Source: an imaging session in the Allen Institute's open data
# Motor cortex cells lose their head start on water that keeps coming

For seventeen minutes, a group of neurons near the surface of one mouse's motor cortex switched on as an approaching water spout passed a particular point, about a second before the tongue touched it. Then, around the ninetieth trial, they lost that lead. The spout kept coming and the mouse kept drinking. The strongest of these cells responded as much as ever, but now only at about the moment of contact.

The session was meant to show a single neuron learning to control that spout. The chosen neuron was nearly silent, and noise and drift in its signal delivered the water instead. That accident left something useful: a cortical circuit given almost the same free drink 138 times while the animal's licking ran down. Most of the cells that led the first drinks no longer led the last. Another twenty cells saved their strongest activity for three brief episodes between drinks.

## The circuit and the experiment

Excitatory neurons in layer 2/3 of motor cortex combine input from sensory cortex, thalamus and one another, and pass the result to the deeper cells that command movement. Here 203 of them were imaged 122 µm below the surface of primary motor cortex, in a head-fixed, water-restricted male mouse about ten months old. They carried the calcium indicator GCaMP8s, tethered within the cell body. Activity is given below as the percentage rise of fluorescence above a cell's resting level, an indirect measure of firing. The cells also carried a light-gated channel, but no stimulation was recorded.

On each trial a tone sounded and the spout, or port, began a 7 mm journey toward the mouth. It advanced whenever one "conditioned" neuron was brighter than a threshold. A lick after its arrival released water, and a few seconds later the port withdrew. In published work with this task, mice raise the conditioned neuron's activity within tens of trials, and brief bursts pull the port in (Daie et al., 2026, bioRxiv preprint).

This session held 144 trials in 27.5 minutes, after a short recording at rest. The mouse's earlier training is unknown. Its behaviour is known only from contacts with the port, so whisking, paw movements and licks that missed were invisible.

## The conditioned neuron barely drove the port

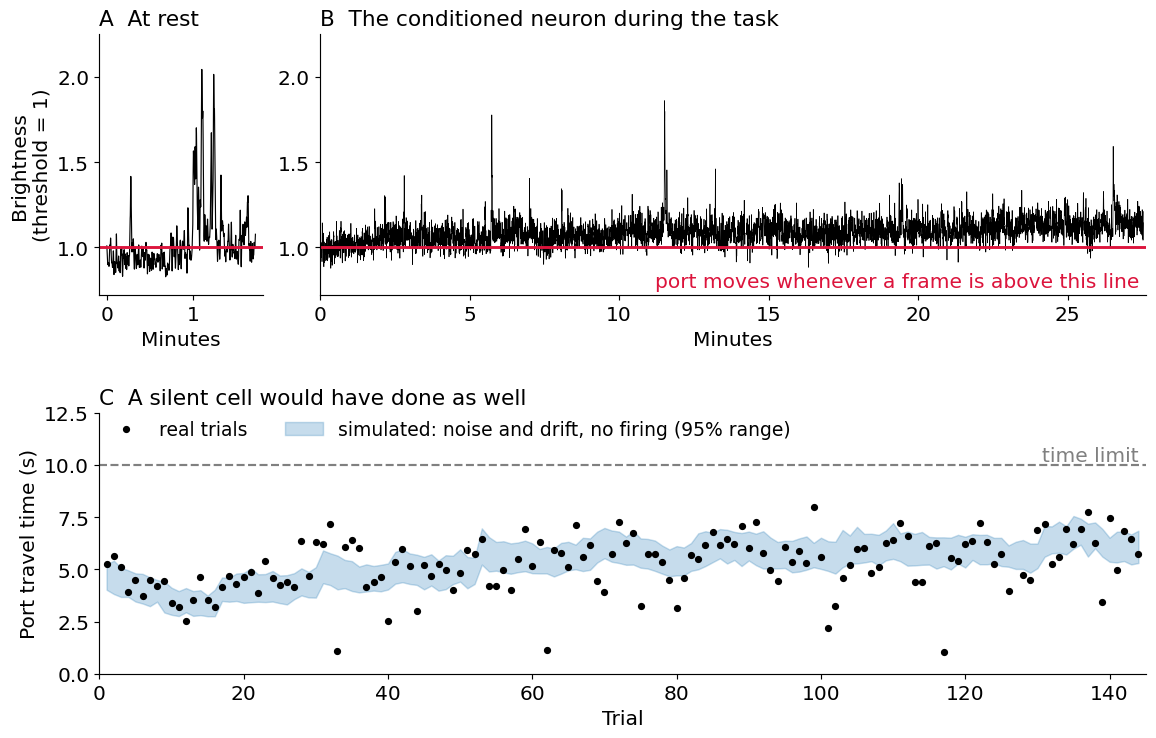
In the signal that controlled the port, the conditioned neuron gave only ten clear calcium transients (rises above 25%) during the whole task; a cleaner outline of the cell shows about 18. The control signal spent 0.4% of the task above that level, against 9% of the rest period, where the cell's activity came mostly in one 20-second flurry. Yet the port arrived on 143 of 144 trials, and the remaining trial was cut short.

The threshold sat at the cell's median resting brightness, as in the published protocol. Noise between single frames, smoothed away in the figure, was about a quarter of that brightness. Every upward flicker nudged the port forward and no downward flicker pulled it back. The cell's baseline also brightened by 14%, much as the surrounding tissue did. A simulated cell with this noise and drift but no transients completed every trial, in a median of 5.5 s against the real 5.3 s. Without the drift it overran the protocol's 10 s limit on about a quarter of trials. Real journeys varied more than simulated ones, partly because the control signal sometimes froze. The real transients supplied about 3% of the drive. The gain was lowered six times, 2.5-fold in all, but this only lengthened the journey from about 4.3 to 6.2 s.

The neuron could move the port: its two largest bursts brought it in within 1.2 s. But there was little sign of learning. Seven of its ten transients came during approaches, which filled 46% of the time, and chance could explain that (p = 0.11). Over the first 40 trials its activity just before arrival grew faster than that of 98% of cells, but the rise rested on two trials. Over the whole session there was no trend. Probably nothing was learned because water came whether the cell fired or not.

## Drinking excites half the cells and suppresses few

Much of the rest of the circuit was organised around the drink. Ninety-seven cells (48%) rose reliably shortly before, during or after licking, compared with the same traces shifted in time, and 61 rose by more than 5%. Their peaks spread from about 0.3 s before the first contact to 3 s after it, in an order that repeated between alternate trials (rank correlation 0.67). The load was uneven. Ten cells carried 45% of the summed rise in the first second.

The port's arrival was not enough. On five late trials it came within reach and the mouse never touched it, and the cells that normally rose with licking stayed quiet (−3%, against +9% on late drinks). They probably follow movements of the mouth and body, or the sensations these produce. Water and licking nearly always came together, so the two cannot be separated here.

Suppression was slight. Twenty-four cells (12%) only ever dipped around drinking, by a median of 3%, and just four dipped by more than 5%. Some small dips vanished when the glow of surrounding tissue was left unsubtracted, so this count is generous. Calcium imaging also cannot show inhibition of a cell that is already silent.

## Early cells respond to a place on the port's path

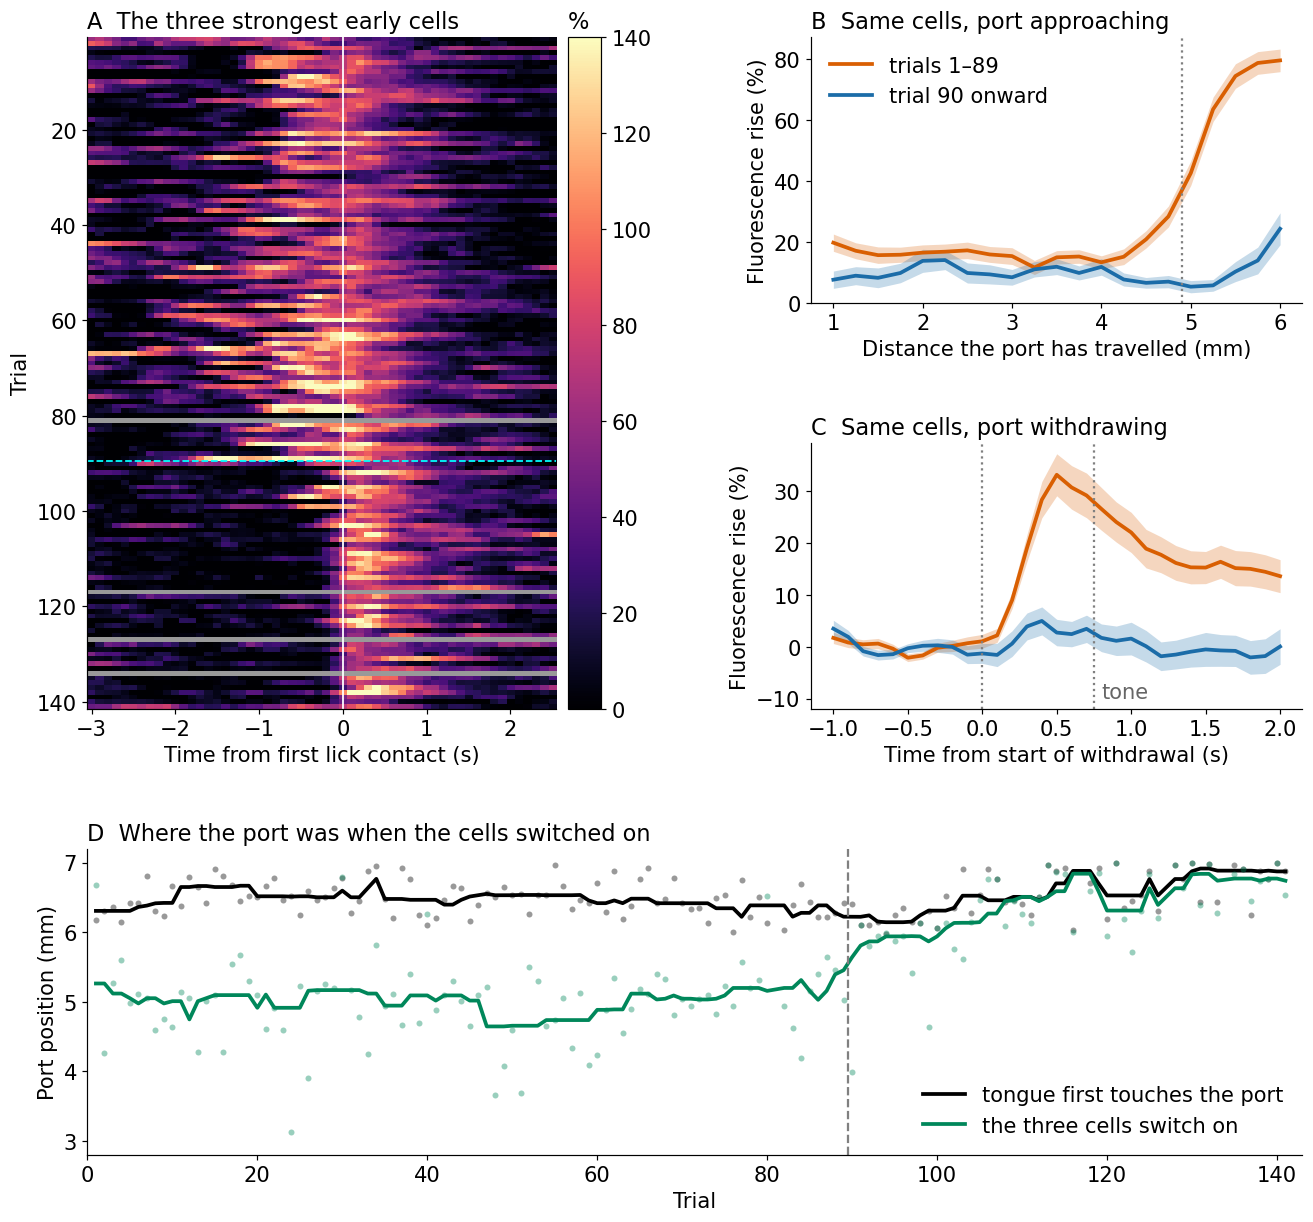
Some cells became active well before the tongue touched the port. This looks like preparation to lick, but its timing followed the port more closely than the contact. The three strongest of these early cells were nearly flat through the first 4 mm of travel, then climbed steeply as the port passed 4.9 mm (panel B). The same position emerged from odd and even trials separately. Their average rise was twice as steep when timed from that position as when timed from the first contact.

They were not counting time from the tone, because the port took anywhere from about 2 to 5 s to get there. First contact followed a median of 1.0 s later. During the first 89 trials, 32 cells (16%) stepped up as the port passed the 5 mm mark, counting only trials on which contact was still at least 0.6 s away. None did so at 2, 3 or 4 mm.

The port's withdrawal excited many of the same cells (panel C shows the three strongest). Seventeen cells responded to it, and 11 of them belonged to the early group, where chance predicts about three. Their response was half complete 0.26 s into the withdrawal, shortly after the port passed back through the 5 mm mark at 0.18 s. The tone excited at most two cells, although it came so soon after the withdrawal that a small response could be hidden.

Touch is the likeliest trigger. In the published apparatus, a pole on the port lets the whiskers sense its approach (Daie et al., 2026), and whisker signals are known to reach frontal motor areas on the way to a lick (Esmaeili et al., 2021, Neuron). My guess is that the port met the whiskers or face at about 5 mm. These cells would then report either that touch or a movement it immediately provoked, such as a first lick that fell short.

## Around trial 90 the early cells lose their lead

Panel A of the same figure follows the three cells through the session (grey rows are trials without a usable first lick). Before trial 90, their activity just ahead of contact averaged 70% and exceeded 25% on nine trials in ten. Afterwards it averaged 10% and exceeded 25% on two in ten, with clear relapses on trials 97 and 99. Each cell, taken alone, put the change at trial 90 or 91. A single step explained 46% of the trial-to-trial variance, while a steady decline explained 26%.

The wider group changed too. From trial 90 onward, at most one cell responded reliably at the 5 mm mark, whereas equally small samples of earlier trials revealed 12 to 24. The withdrawal response of the 17 cells fell from 15% to 3%, although that decline began some 15 trials sooner.

The three leading cells had lost their head start but kept their strength. Their peak responses were 141%, 57% and 54% before the change, and 148%, 58% and 73% after it. Each simply rose 0.5 to 0.9 s later, within about 0.15 s of contact. Bleaching or loss of focus cannot delay a response while preserving its size, and the port's gain had been constant since trial 53.

Measured along the port's path, the change was more drawn out (panel D). The cells switched on at a median of 5.0 mm up to trial 89, at 5.9 mm over the next 13 trials and at 6.6 mm thereafter. The tongue's first contact shifted too, from 6.5 mm to about 6.2 mm and then to 6.8 mm, so for a time the gap closed from both sides. The mouse had not stopped licking ahead of the water. It still touched the port before the end of its journey on 37 of 49 later drinks, against 77 of 88 earlier ones.

The cells may have two inputs, one from the approaching port and one from the lick, of which only the first closed. Or they may mark a single event, such as the first reach or touch, that came later and later. The mouse may simply have stopped holding its whiskers forward or licking at a port still out of range. Any of these could reflect a change of state. Mice in whisker tasks move between attentive and disengaged states over minutes, with accompanying changes in movement, pupil and cortical activity (Bueno-Junior et al., 2026, eNeuro). Here the change came well after the bouts of licking had begun to shorten, but 44 trials before the mouse first ignored a normal approach. Its one earlier miss, on trial 117, came when a frozen signal rushed the port in.

## Different cells lead the first and last drinks

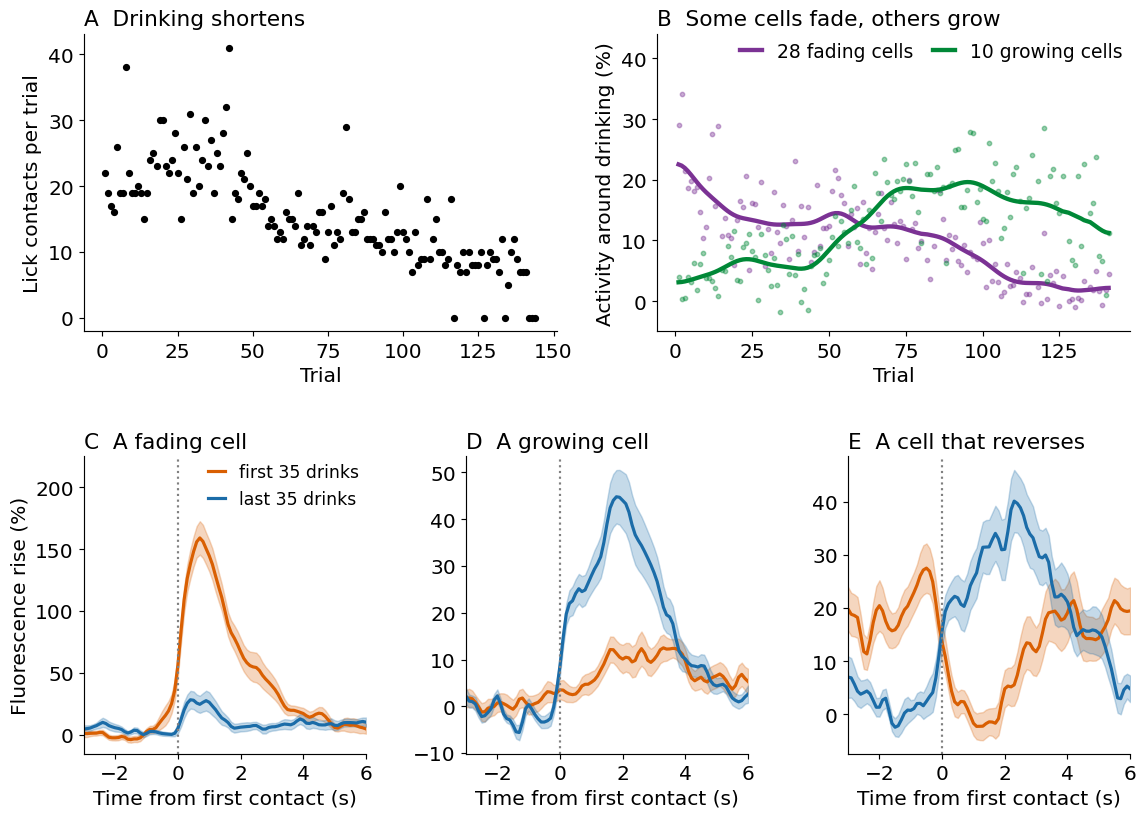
The mouse behaved like an animal becoming sated. Between its first and last 35 drinks, contacts per trial fell from a median of 22 to 9, and licking after the water shortened from 2.4 to 0.65 s. The first licks after the water still came at about nine per second; what went was the long, slower tail of each bout. The mouse ignored the last three arrivals altogether.

The circuit did more than turn down. Of the 97 drinking-related cells, 28 faded, from 16% to 3% on average over the four seconds around a drink, though the count ranges from 15 to 32 with the definition of resting level. Ten grew, from 5% to 15%. The net activity of all 97 fell by about 40%, and only two of the ten most active cells at the start, both of them early cells, were still among the top ten at the end. The pattern across cells was almost identical between alternate drinks within either period (correlation 0.96 to 0.97), but correlated only 0.55 between periods. All 26 cells that showed a trend on one half of the trials, taken alternately, changed in the same direction on the other half.

Shorter bouts do not explain the fading. In the first 0.6 s after contact the tongue met the port slightly more often on late trials than on early ones (5.6 against 4.7 contacts), yet the fading cells fell from 29% to 3% in that window. The growing cells outlasted the movement. They stayed above half their peak until 2.8 s after first contact, when late bouts ended by about 0.9 s, though the indicator's slow decay accounts for some of this.

Changes in the image probably contribute. Some 15 cells lost more than a quarter of their resting brightness as the tissue around them darkened, and cells that dimmed tended to fade (rank correlation 0.43). But the dozen or so fading cells whose brightness held within 10% still fell from 12% to 2%. Only two to four of the growing cells were that stable, so the growth is less secure.

One cell changed in a way that dimming or brightening cannot produce (panel E). Early on it was active during the approach and fell back to rest while the mouse drank, dropping by 18 percentage points. Late in the session it was quiet during the approach and rose by 20 points with drinking, starting at the first contact. Its resting brightness changed by less than 10%. At every stage, though, it was active just after licking ended, and shorter bouts brought that activity forward. It may follow a posture or movement whose place in the trial shifted.

A plausible guess is that the fading cells depend on thirst or on the vigorous posture that goes with it, while the growing cells accompany swallowing or pulling away. The two groups did not simply trade places. The growth came mostly between trials 45 and 75, as the bouts shortened, while the fading cells held nearly level (panel B). Satiety, fatigue and elapsed time all advanced together, so none can be singled out.

## Twenty cells wait for something else

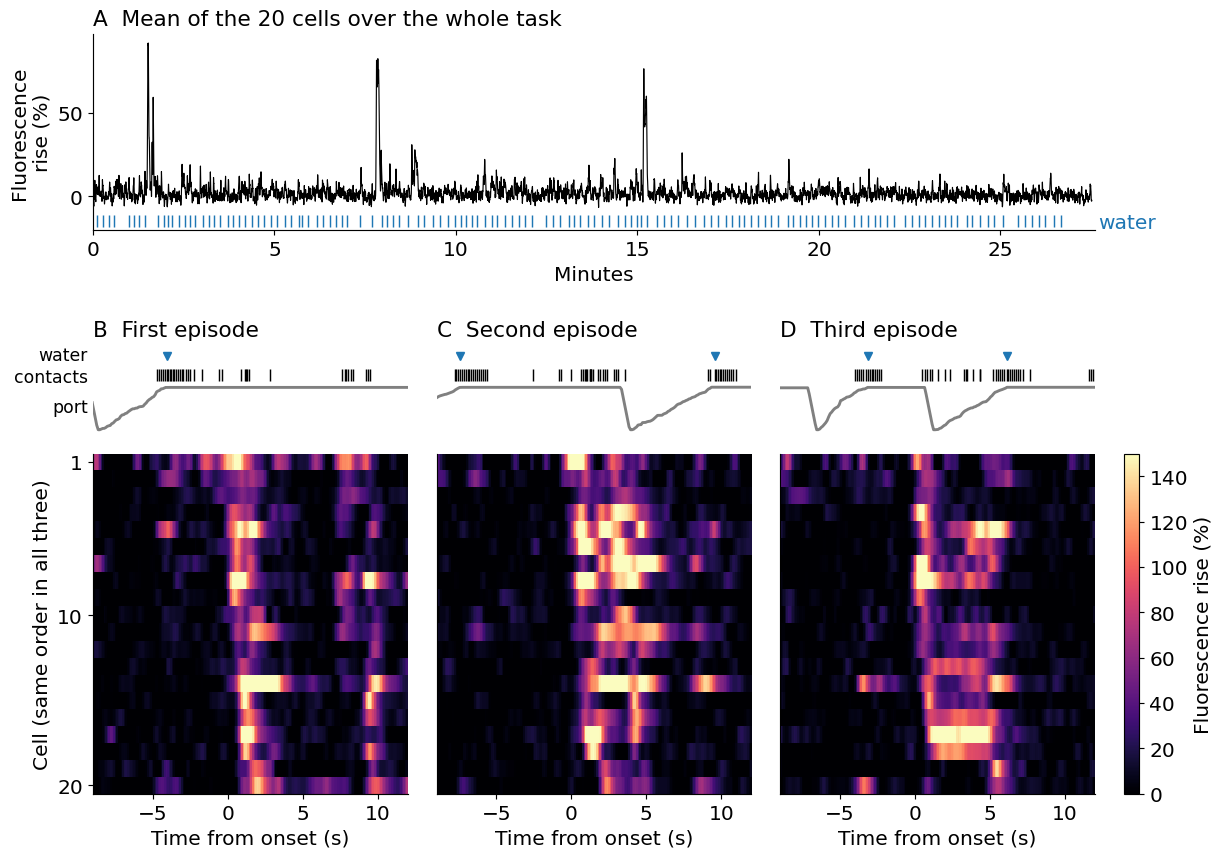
At 1.5, 7.8 and 15.2 minutes, a largely different set of cells erupted for about 3.5 to 6 s. The first episode had a weaker echo some eight seconds later. In each episode, 31 to 41 cells reached the top 1% of their own activity, against about nine in an ordinary stretch of similar length and about 27 in the next busiest.

Membership was strikingly stable. Of the 22 cells recruited in both of the first two episodes, 20 returned in the third, compared with 12% of all other cells. These twenty averaged 50% to 67% during the episodes and only 5% during drinking, to which about a third of them also responded. Eighteen reached their session maximum in or just around the episodes, and five were almost never active at any other time. They also switched on in a similar order, spread over one to two seconds. The order in the first episode predicted that in the second and third (rank correlations 0.70 and 0.83), although those two agreed less well with each other (0.45).

A jolt of the brain is an unlikely cause. The cells rose at different moments, no cell dimmed sharply, and the surrounding tissue brightened by only 5% to 8%. Nor was this just licking without water, since other unrewarded bouts raised the group by 7% at most.

The port's sensor gives a clue. Each episode began 3 to 7 s after a reward and came with irregular contacts, unlike the even beat of drinking. Only 12 of the session's 2,226 contacts occurred with the port less than 5 mm along its path, apparently beyond the tongue's reach. Eleven fell within the third episode and one within the second; during the first, the port stayed at the mouth. Something other than the tongue was probably touching it. My guess is a forepaw, during grooming or a grab at the spout. If so, a tenth of the imaged cells prefer an action that the task never asked for, and several of them would pass for silent in any recording that missed those few seconds.

## What this session adds

In this one mouse, superficial motor cortex held overlapping groups of cells for the approach of water and for drinking, and a largely separate group for a rare action, perhaps made with the paw. The first two changed greatly within half an hour, with no good evidence that the conditioned neuron had learned anything. That matters for experiments on learning, which often compare early with late trials and look closely at activity before movement. Here a one-second lead vanished, most of the leading cells were replaced and one neuron reversed its response, while the mouse collected water on 96% of trials without having to earn it.

